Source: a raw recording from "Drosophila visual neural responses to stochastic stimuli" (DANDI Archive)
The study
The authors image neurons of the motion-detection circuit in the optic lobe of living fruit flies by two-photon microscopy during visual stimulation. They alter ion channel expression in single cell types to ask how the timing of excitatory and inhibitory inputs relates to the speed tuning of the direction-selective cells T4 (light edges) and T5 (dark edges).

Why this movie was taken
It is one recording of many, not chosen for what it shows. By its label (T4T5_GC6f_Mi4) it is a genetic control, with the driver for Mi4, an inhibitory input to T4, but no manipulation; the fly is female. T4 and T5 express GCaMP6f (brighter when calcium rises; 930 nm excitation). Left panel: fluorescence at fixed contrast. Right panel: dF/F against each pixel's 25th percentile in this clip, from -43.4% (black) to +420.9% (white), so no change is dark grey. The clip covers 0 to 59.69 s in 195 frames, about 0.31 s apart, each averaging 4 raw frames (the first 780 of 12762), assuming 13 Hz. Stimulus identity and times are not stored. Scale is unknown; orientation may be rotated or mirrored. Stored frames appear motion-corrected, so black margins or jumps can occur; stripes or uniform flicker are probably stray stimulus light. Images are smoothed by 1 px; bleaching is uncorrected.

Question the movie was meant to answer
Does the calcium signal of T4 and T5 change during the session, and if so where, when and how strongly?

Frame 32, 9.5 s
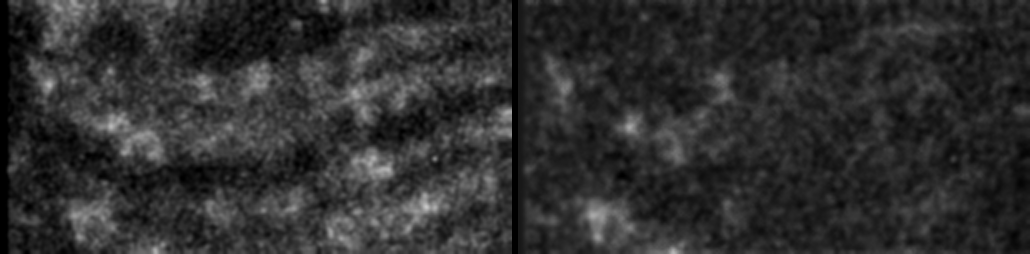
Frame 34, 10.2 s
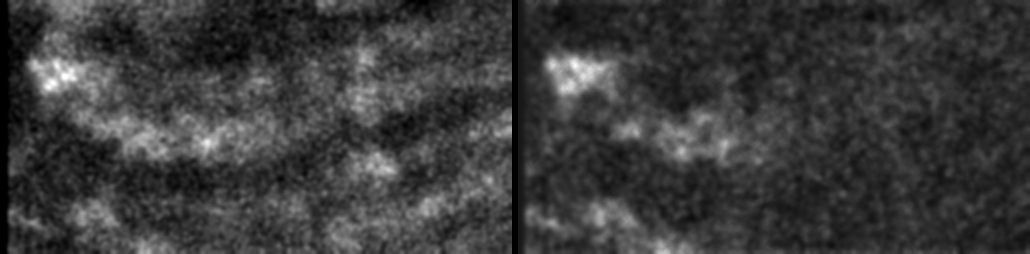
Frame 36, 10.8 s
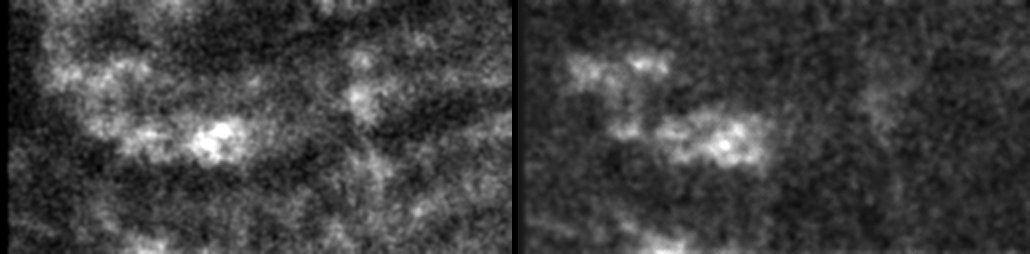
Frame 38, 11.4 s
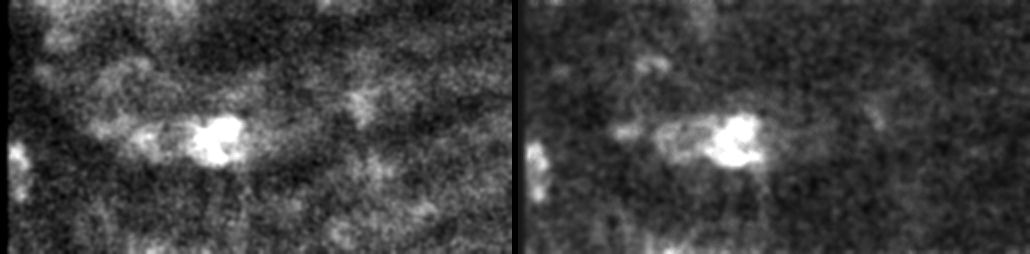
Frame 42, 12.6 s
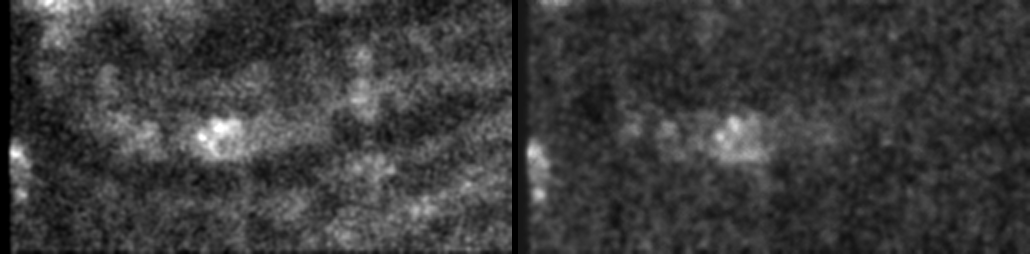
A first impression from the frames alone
Brightening and dimming recruit separate neighbouring terminal sets in one band. Seen: the lower side and marginal group respond in all three stray-light rises (from about 8.3, 33.2 and 57.5 s). The upper side responds in both falls (from about 23.1 and 47.7 s). The earlier measurements in the notes give high pattern correlations within a kind and near-zero ones between kinds. Established: T4 and T5 axons of the same direction subtype end in the same lobula plate layer. Light and dark edges moving the same way over the same place would therefore be expected to light up overlapping terminals, not adjacent strips. Inference: either the light and dark edges differ in direction or position, or T4 and T5 terminals are sorted within a layer at a finer scale than usually assumed. 'T4 for rises, T5 for falls' does not by itself explain the spatial split.

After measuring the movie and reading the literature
One fly's motion-cell strips split by light/dark
In one of four unmanipulated control flies that could be measured cleanly, neighbouring strips of motion-sensing nerve processes lit up separately for brightening and for dimming, while in the other three, strips were shared mainly according to the order of the stimulus sweep; the cause is untested.

What could not be tested comes first: no stimulus log, no separate T4 and T5 labels, no identified compartment, and only one minute. The dark-edge sweep order in this fly is not significant.

T4 cells report moving light edges and T5 cells moving dark edges. Their terminals are layered in the lobula plate by direction, so both edge types moving one way should light the same layer (established).

The first reader's observation holds. In 3 of 3 rises of stray light the lower strip of the band is strong (508-732) and the upper weak (136-150); in 2 of 2 falls the upper is strong (244, 356) and the lower weak (94, 140). Band maps correlate 0.76-0.94 within a polarity and about zero between. Pre-event baselines, a second background estimate and event means give the same result; saturation and drift are too small to cause it. The split is not complete: some lower-strip pixels fire in the first fall, one patch fires near 19 s, and the right of the field shows it weakly.

Event timing is the same in all movies. In rec_15982711 the first rise and fall sweep one way and the second pair the other. In three cleanly usable controls, maps pair by that order: polarity similarity exceeds direction similarity in 0 of 184 windows, against 149 of 154 in this fly (windows overlap, so the fly is the unit: 1 against 3). The contrast is not uniform. One control's block counts lean to polarity, event means are weaker, and the Mi4-TNT fly has this fly's sign, though its falls are near noise.

In this fly the lower strip answers light edges sweeping in both orders (rho 0.88 and -0.90). A pure direction map would not predict that. Whether dark edges followed the same pairing here is inferred from common timing. Hence 'light and dark differed in direction' is disfavoured, not excluded, and fine T4/T5 sorting is not supported as a general rule.

The account I commit to, at about 40%, is weakly direction-selective, off-axis drive with T4 and T5 unequally represented in two adjoining strips, probably two layers. It leaves the inequality unexplained. T4 and T5 dendrites in the plane are the main alternative.

The source paper could not be opened. The nearest paper read subdivides layers by direction, alike for T4 and T5. What remains new is one fly's polarity split. The rest of this recording, with stimulus and compartment identified, would settle it.

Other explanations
1. Dendrites in the plane, about 22%. T4 dendrites (M10) answer light and T5 dendrites (Lo1) dark, with directions mixed. For: gives polarity split and weak direction dependence with known anatomy. Against: adjoining strips, four-banded look, cell-body-like blobs above, alternation in the lower bands. No test in this movie identifies the compartment.
2. Light and dark edges differed in direction or position in this fly, about 15%. Against: shared event timing and pairing in other flies, and the lower strip answers both light sweeps. For: fall sweep order in this fly is not significant, and some mismatched stray-light profiles correlate 0.80-0.84.
3. Fly state, unusual expression, mislabelling or other, about 13%. The TNT fly shares the sign of the effect, a weak lead only.
4. T4 and T5 sorted into fine sublayers, about 6%. For: split in two band pairs. Against: 0 of 3 clean controls.
5. Artefact of motion, baseline, averaging or display, about 4%. Frame shifts have SD 0.2-0.3 px, at most 1.3. Saturation is below 1% of band pixels in rise 1. Averaging 4 raw frames (0.31 s) and 1 px smoothing cannot move signal between strips about 28 px apart. A 25th-percentile baseline could mix light levels, but pre-event baselines give the same result. The 60 s excerpt is the real limit: it gives one or two events per condition. Axial movement is not measurable.

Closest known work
PMC8769539 (opened, passages) is nearest: GCaMP6f in T4/T5 terminals of the lobula plate with ON and OFF edges; tuning in layers A and B splits into classes by dorsoventral position and shifts gradually along layers, for T4 and T5 alike. Same cells, indicator and edge type. Differs: subdivision by direction, not polarity. Left as new: a polarity split between adjoining strips that persists over two opposite light-edge sweeps, in one fly.
PMC13211874 (opened, passages): ON/OFF edges in four directions used to pick T4/T5 terminals; blocking C2/C3 lowers direction selectivity in all layers. Differs: a manipulation, and no spatial ON/OFF split in the passages read.
PMC6338461 (opened, passages): T4 dendrites in M10, T5 in Lo1, subtypes each ending in one layer. Basis of the dendrite rival.
PMC5047565 (opened, passages): lobula plate maps for gratings; does not separate ON from OFF.
PMC5582866 (abstract only): T4 and T5 subtypes share a directional mechanism.

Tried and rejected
Sweep order of falls in this fly, by time centroid: not significant, so my earlier claim of confirmed pairing for fall 1 is withdrawn.
Stray-light shape as a direction fingerprint: rise1-fall1 0.89 and rise2-fall2 0.73 against rise1-rise2 0.54 in the main movie, but mismatched pairs reach 0.80-0.84 at the lag limit, and in the other flies the pairing is mixed. Not decisive.
Rise 3 as a third direction: correlates 0.82-0.86 with other rises here, but resembles rise 1 in rec_15982711 and rec_15983107 (0.65, 0.70), so not independent.
Second-best-event count as a universal test: in rec_15983107 it disagrees with the correlation test and depends on threshold: 69% direction in pixels, 44% polarity... majority 116 to 90 in blocks.
Event means instead of maxima: same in the main band; weaker or mixed in controls, partly because windows include tails.
Drift, saturation, percentile baseline: tested, do not explain it.
TNT and CT1 flies as full tests: rejected for weak falls and lost frames.

